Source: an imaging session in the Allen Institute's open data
# A visual cortex that registers the changes its mouse lets pass

Judged by its licks, this mouse was poor at its job. It was meant to lick whenever a flashing picture changed, and it did so in time for only 29% of changes. Its legs told another story. It ran for most of the hour and braked at three quarters of the changes it met while running, often without licking at all. Its primary visual cortex (V1) signalled more changes still, and signalled those the mouse ignored almost as strongly as those it answered.

The cortex held a surprise of its own. Running did not lift activity evenly through the tissue. It raised the average activity of one thin band of small, packed cells and barely moved that of the cells above.

## The circuit and the experiment

Signals from the eye pass through the thalamus and arrive mainly in layer 4 of V1. Layer 4 drives layers 2 and 3 above it, and these in turn drive output cells in layer 5. Layer 1, at the surface, holds a scattering of inhibitory neurons among axons from distant areas.

In this six-month-old female mouse, neurons of all classes made the calcium sensor jGCaMP8s, tethered to ribosomes to keep it in the cell body. The recording followed 3,634 neurons, about 11 times a second, in eight stacked planes 400 µm wide. Activity is given as percent change in fluorescence (ΔF/F). Excitatory and inhibitory cells cannot be told apart.

The planes lay at nominal depths of 31 to 264 µm. The top one was sparse, like layer 1. Cells were small and most crowded around 194–221 µm, as in layer 4, and larger and sparser at 264 µm, as in upper layer 5. Those layers normally lie much deeper, so either this cortex was thin or compressed, or the depths are understated. The layer names are a reading of the tissue's appearance.

The session was a training stage of a change-detection task. One of eight natural images flashed for 0.25 s every 0.75 s. A lick within 0.75 s of a switch of image earned water, and licking too early postponed the switch. There were 272 scored changes, and 176 flashes were left out without warning. Five minutes of grey screen came before and after the task, then ten showings of a 30-second film. All measurements below come from this one session.

## 1. The legs report changes that the tongue misses

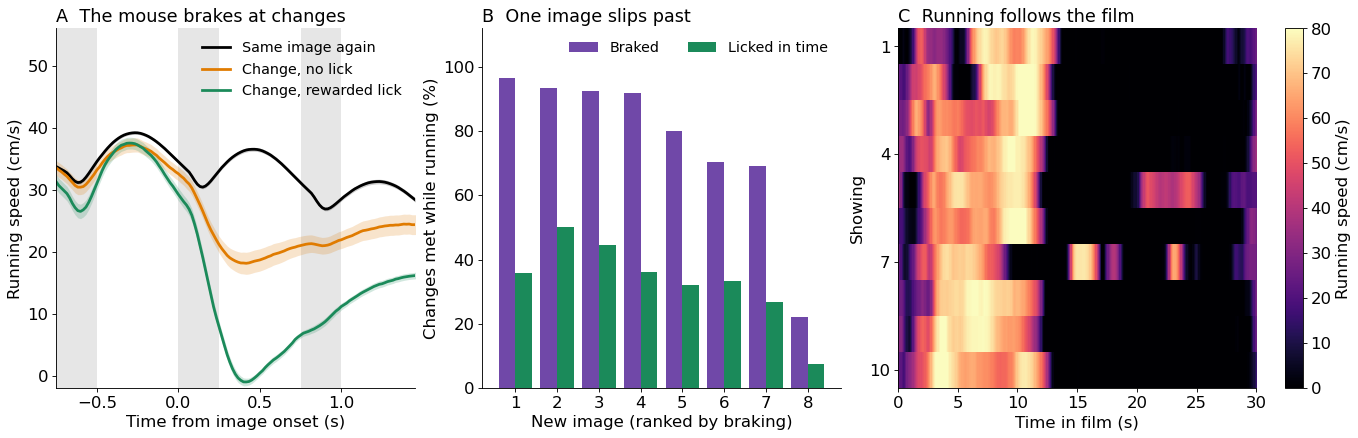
The mouse ran in time with the flashes (panel A; grey bars mark images). It slowed as each flash approached and surged forward when the image proved to be the same. The swing was 11 cm/s early in the task and 4 cm/s by the end. When a flash was omitted, the surge did not come.

When the image was new, the mouse braked, meaning that it lost at least half its speed within about half a second. Of 215 changes met while running, 77% drew a brake and 33% a rewarded lick. Only 10% of repeats drew a brake, and about 6% a lick. Speed departed from its usual course 0.12 s after the change and was lowest at 0.43 s, before the typical first lick at 0.56 s.

Braking was more than a side effect of drinking. Among changes followed by no lick for 1.5 s, 54% still drew a brake, against 5.5% of lick-free repeats. In the first twenty minutes the mouse braked at 89% of the changes it met running, yet earned water on only 24% of all changes. Some failures were plain slowness: 52 of the 192 misses were followed by an unrewarded lick, typically about a second after the change.

Effort also came and went. Between minutes 25 and 50 the mouse earned water on 61% of changes. In the five minutes before that stretch and the ten after, it nearly stopped licking and won one reward from 88 changes. Even then it braked at about half of those it met running.

The likely reading is that the mouse responded in two steps, first stopping and then licking, and often stalled after the first. Whether the brake is learned preparation or an innate reaction to something new is open. Either way, the lick score understates what this animal saw.

## 2. V1 signals a change whether or not the mouse acts

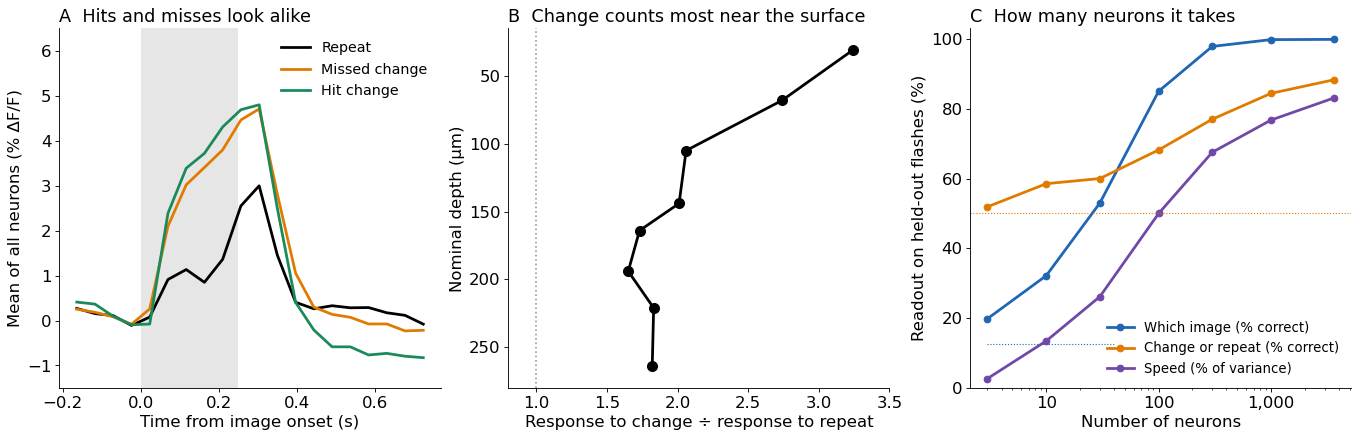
Neurons answered a preferred image about twice as strongly when it was new as when it was repeated, 25% against 13% ΔF/F. The advantage grew toward the surface (panel B). It was 1.7- to 1.8-fold from 164 µm down, 2.7-fold at 68 µm and 3.2-fold among the 30 or so responsive cells of the top plane.

The signal was nearly indifferent to the outcome (panel A). The average neuron rose by 3.7% on hits and 3.6% on misses, although the well-driven cells were about a tenth stronger on hits. A weighted sum of all the cells, tested on trials it had not seen, told changes from repeats with 88% accuracy. It reached 79% within roughly the first 0.15 s, when braking had hardly begun, so the signal is unlikely to be an echo of stopping.

While the mouse ran, this readout caught 97% of hits and 93% of misses, and wrongly flagged 7% of repeats. It even caught 43 of the 49 changes that drew neither a brake nor a reward. For a given image, the cells could tell a hit from a miss 69% of the time, where chance is 50%. But their activity before the change did nearly as well, at 66%, so this probably reflects the mouse's state more than its decision.

The signal was less reliable when the mouse was slow or standing. The readout caught only about half of those 57 changes. One built on slow trials alone was right about 70% of the time, against 87% for as many running trials.

The probable mechanism is adaptation. Repetition weakens the pathways for the current image, and a new image arrives through rested ones. Adaptation added at each synapse would explain why the contrast grows toward the surface, though not why it stays low in the deepest plane, supposedly further downstream. Adaptation also predicts that a pause should make an old image look partly new, and it did. After an omission, the unchanged image evoked an intermediate response of 19%, and the mouse braked 39% of the time. It braked at only 8% of the omissions themselves. Hu and colleagues (2021, PLoS Computational Biology) found the same error in licking and reproduced it with a model of depressing synapses.

## 3. The image the mouse overlooks has a weak, late change signal

One picture, number 36 in the Allen catalogue and ranked eighth in the first figure, rarely stopped the mouse. Changes to it drew a brake 6 times out of 27, against 85% for the other seven images. They earned water twice in 34 chances. Yet changes away from this picture drew a brake 26 times out of 27. The mouse could tell it from the others, but mostly in one direction.

V1 was not blind to it. The population identified the picture on 97% of its arrivals and eventually flagged 23 of the 27 as changes. Within the first 0.15 s, however, it flagged only about half, against 89% for the other images.

Across the eight images, the strength of this early change signal tracked braking closely (rank correlation 0.88). For a given image it was about the same with or without a brake, so it seems to belong to the picture and not to the movement. The sheer size of the opening volley was a poorer guide (0.31). Picture 36 raised the average neuron by only 0.7% ΔF/F, against 3.8% for the strongest image, but a second image with an equally weak volley drew brakes 93% of the time.

An animal that waits for a sudden rise in the cells that signal a change would make just this one-way error, and Hu and colleagues describe such asymmetries. With only eight images in one mouse, the link is suggestive and not proved.

## 4. Running lifts one thin band of cortex

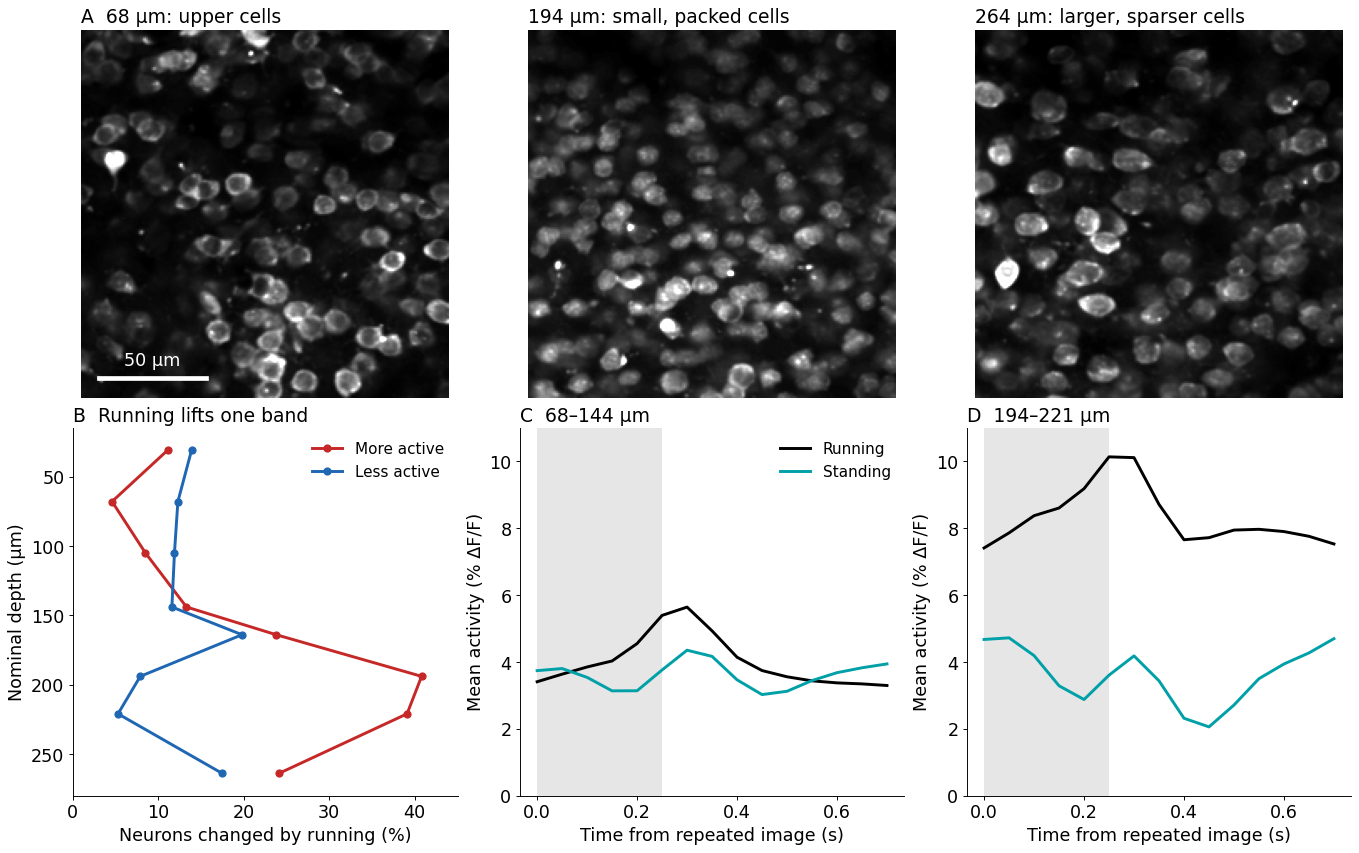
With the image and the time in the session matched, running raised the activity of 23% of neurons and lowered that of 12%. Time-shifted data produced such effects in 0.3%. Individual cells kept their tendency from the earlier to the later part of the task (correlation 0.74).

The cells that gained were concentrated in the band of small, packed neurons at 194–221 µm (panels A and B). There, 40% rose and 7% fell. The mean signal went from 3.6% to 8.3% ΔF/F, and the firing inferred from calcium transients rose by roughly a third. At 68–144 µm only 9% rose while 12% fell, and the mean moved from 3.6% to 4.0%. Just 43 µm below the band, gains and losses nearly cancelled again. The band behaved almost like a switch, coming close to its full level at 10–25 cm/s and adding little at higher speeds.

The upper cells were not untouched. Their responses to preferred images grew about 1.5-fold with running, while those in the band grew about 2.4-fold. What set the band apart was a broad lift that lasted through the gaps between flashes and included cells that no image drove.

Running even reversed the net effect of a repeated image (panels C and D). In the running mouse, the band's activity had risen by 1.7% ΔF/F at 0.2 s after onset. In the standing mouse it had fallen by 1.5%, and it rebounded at 0.3 s before dipping again at 0.45 s. This resembles the 5 Hz ringing that familiar stimuli evoke in V1 (Gao and colleagues, 2021, Journal of Neuroscience). Separate waves of inhibition after the image's onset and offset would look the same.

Movement of the tissue is an unlikely cause. The band's lift was about three times larger in cell bodies than in their surroundings, and it raised the cells' peaks far more than their quiet moments. Running is known to strengthen responses in the visual thalamus (Aydın and colleagues, 2018, Nature Communications). A reasonable guess is that the band inherits this stronger input, and that inhibition keeps the general lift from spreading upward. In keeping with a visual source, the band showed no lift on a grey screen, though only 18 s of standing was available for that comparison. Running and arousal cannot be separated here.

## 5. Omission cells behave as if released by the blank screen

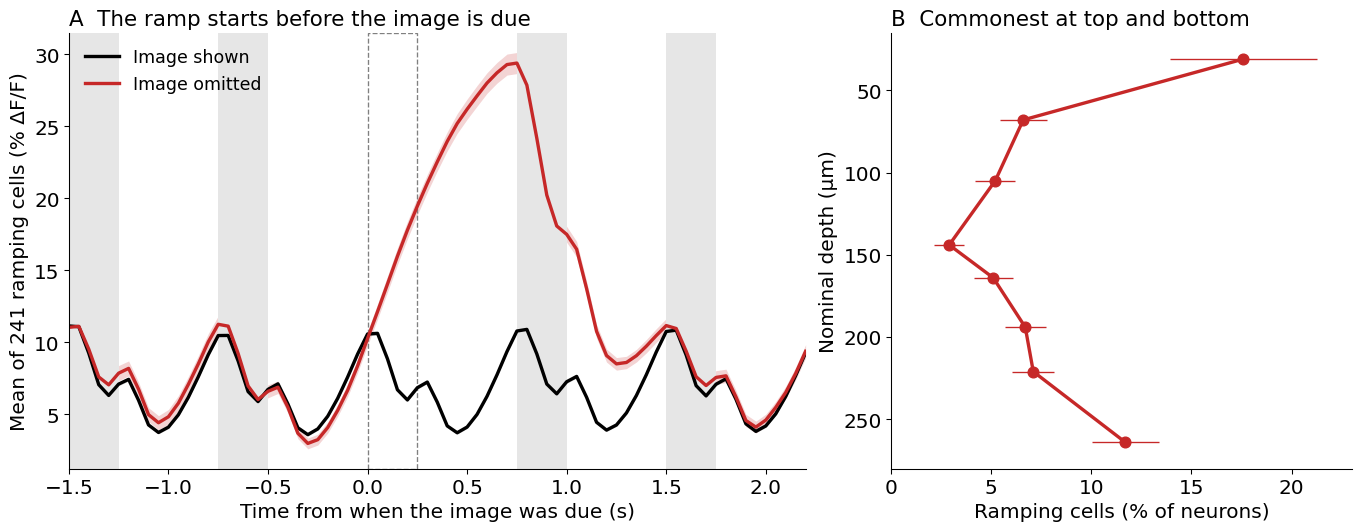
When a flash failed to appear, 241 neurons (6.6%) climbed well above their usual activity. The same test on ordinary flashes picked out a single cell. The group rose on 98% of omissions, about as strongly late in the hour as early, and also on the 11 omissions when the mouse stood still.

These cells made up 18% of the top plane, 3% at 144 µm and 12% of the deepest plane (panel B). The deepest ones had smaller rises, typically 9% ΔF/F against 13–17% elsewhere.

They look like detectors of a broken expectation, but their timing argues otherwise (panel A). They began to climb 0.3 s before every flash was due, and each image cut the climb short. With no image, they simply carried on, from 3% to 30% ΔF/F. Their slope was nearly the same just before and just after the missing flash, 34% and 38% per second.

They were also active when there was no rhythm to break. On the grey screen before the task they were 18% brighter than during the first flashes, against 7% for other cells. The mouse ran faster on the grey screen, but the gap between the groups remained at matched speeds. That steady level was about as high as their peak during early omissions. When the flashes ended, they brightened by 11% and other cells by 1%.

The simplest account is that these cells are active on a blank screen and are pushed down by each image. Inhibitory neurons that make the peptide VIP are known to ramp this way in this task (Garrett and colleagues, 2020, eLife). Electrical recordings also show visual cortical firing ramping straight through omissions (Nitzan and Buzsáki, 2025, Science Advances). The superficial ramping cells may well be VIP or other layer 1 interneurons. The identity of the deep group is unknown.

## 6. Neighbours share little, and a few hundred cells name the image

At least one image drove 44% of neurons by more than 5% ΔF/F, and about half of those cells answered only one of the eight. Driven cells were 30% of the population at 68–144 µm, 62% in the band and 51% in the deepest plane.

Each driven cell's preferences were stable, correlating at 0.91 between separate sets of trials, but neighbours shared little. Cells 15–50 µm apart in one plane correlated at about 0.10, and cells 200–300 µm apart at 0.08. Most of these pairs lay in the band. Cells within the deepest plane correlated at only 0.02, as did cells nearly above one another but more than 130 µm apart in depth. Shared flash-to-flash fluctuations were also faint, falling from 0.02 between close neighbours to 0.01 at a distance.

Most of the resemblance came from a bias toward the same two images, strongest in the band. They were the favourites of 52% of driven cells there, and of about 40% both at 68–144 µm and in the deepest plane. Only the few driven cells of the top plane clearly favoured other images. With each plane's bias removed, near neighbours correlated at 0.03 and distant cells not at all. Individual preferences are thus intermingled, on top of a common bias that may reflect what each picture shows in this patch's part of the visual field. Shared background light could contribute as well.

Such varied cells make an informative code (second figure, panel C). From a single flash, 30 random neurons identified the image 53% of the time, where chance is 12.5%. A hundred reached 85%, and 300 reached 98%. The large cells of the deepest plane were the most informative: 100 of them gave 98%, against 70–84% in every other plane.

Newness was much more thinly spread than identity. A hundred neurons told change from repeat only 68% of the time, where chance is 50%, and 1,000 reached 84%. This fits a signal carried mostly by extra activity in whichever few cells prefer the new image. Running speed lay in between, with 100 neurons accounting for half of its variance and the whole population for 83%.

## 7. The film takes control of the legs

The closing film offered no reward, yet it governed the mouse's running (first figure, panel C). On the grey screens the mouse had run almost continuously at 36–39 cm/s. During the film it sprinted at an average of 62 cm/s from seconds 3 to 11. On nine of ten showings it stopped between 12.0 and 13.6 s, and it stood still for 90% of seconds 14 to 27. Its speed correlated at 0.72 between showings, whereas time-shifted records never exceeded 0.40.

The pattern was there on the first showing, so it was not learned during these five minutes. Something in the scenes, perhaps their motion, probably drives and halts the animal. The film itself was not available to check this.

Sixty percent of neurons repeated their activity pattern across showings, from 39% at 68 µm to 87% in the deepest plane. In this mouse, that reliability cannot all be credited to vision, because the running repeated too. The occasions when the mouse departed from its routine help to separate the two. Activity in the two planes of the band followed those departures, with correlations of 0.20 and 0.32, while no other plane exceeded 0.06. The band's link to running thus reappeared under a quite different stimulus.

## What the session adds up to

This patch of V1 carried an almost perfect record of which image was on the screen. Adaptation probably supplied its sense of what was new, most sharply near the surface, while running raised the level of activity in what looks like the input layer. A small group of cells filled the gaps between images. When the running mouse missed a change, the information was nearly always present in V1 and had often reached the legs. For one image it came weakly and late. Most other failures probably arose beyond V1, in the willingness to work or in turning a noticed change into a timely lick.

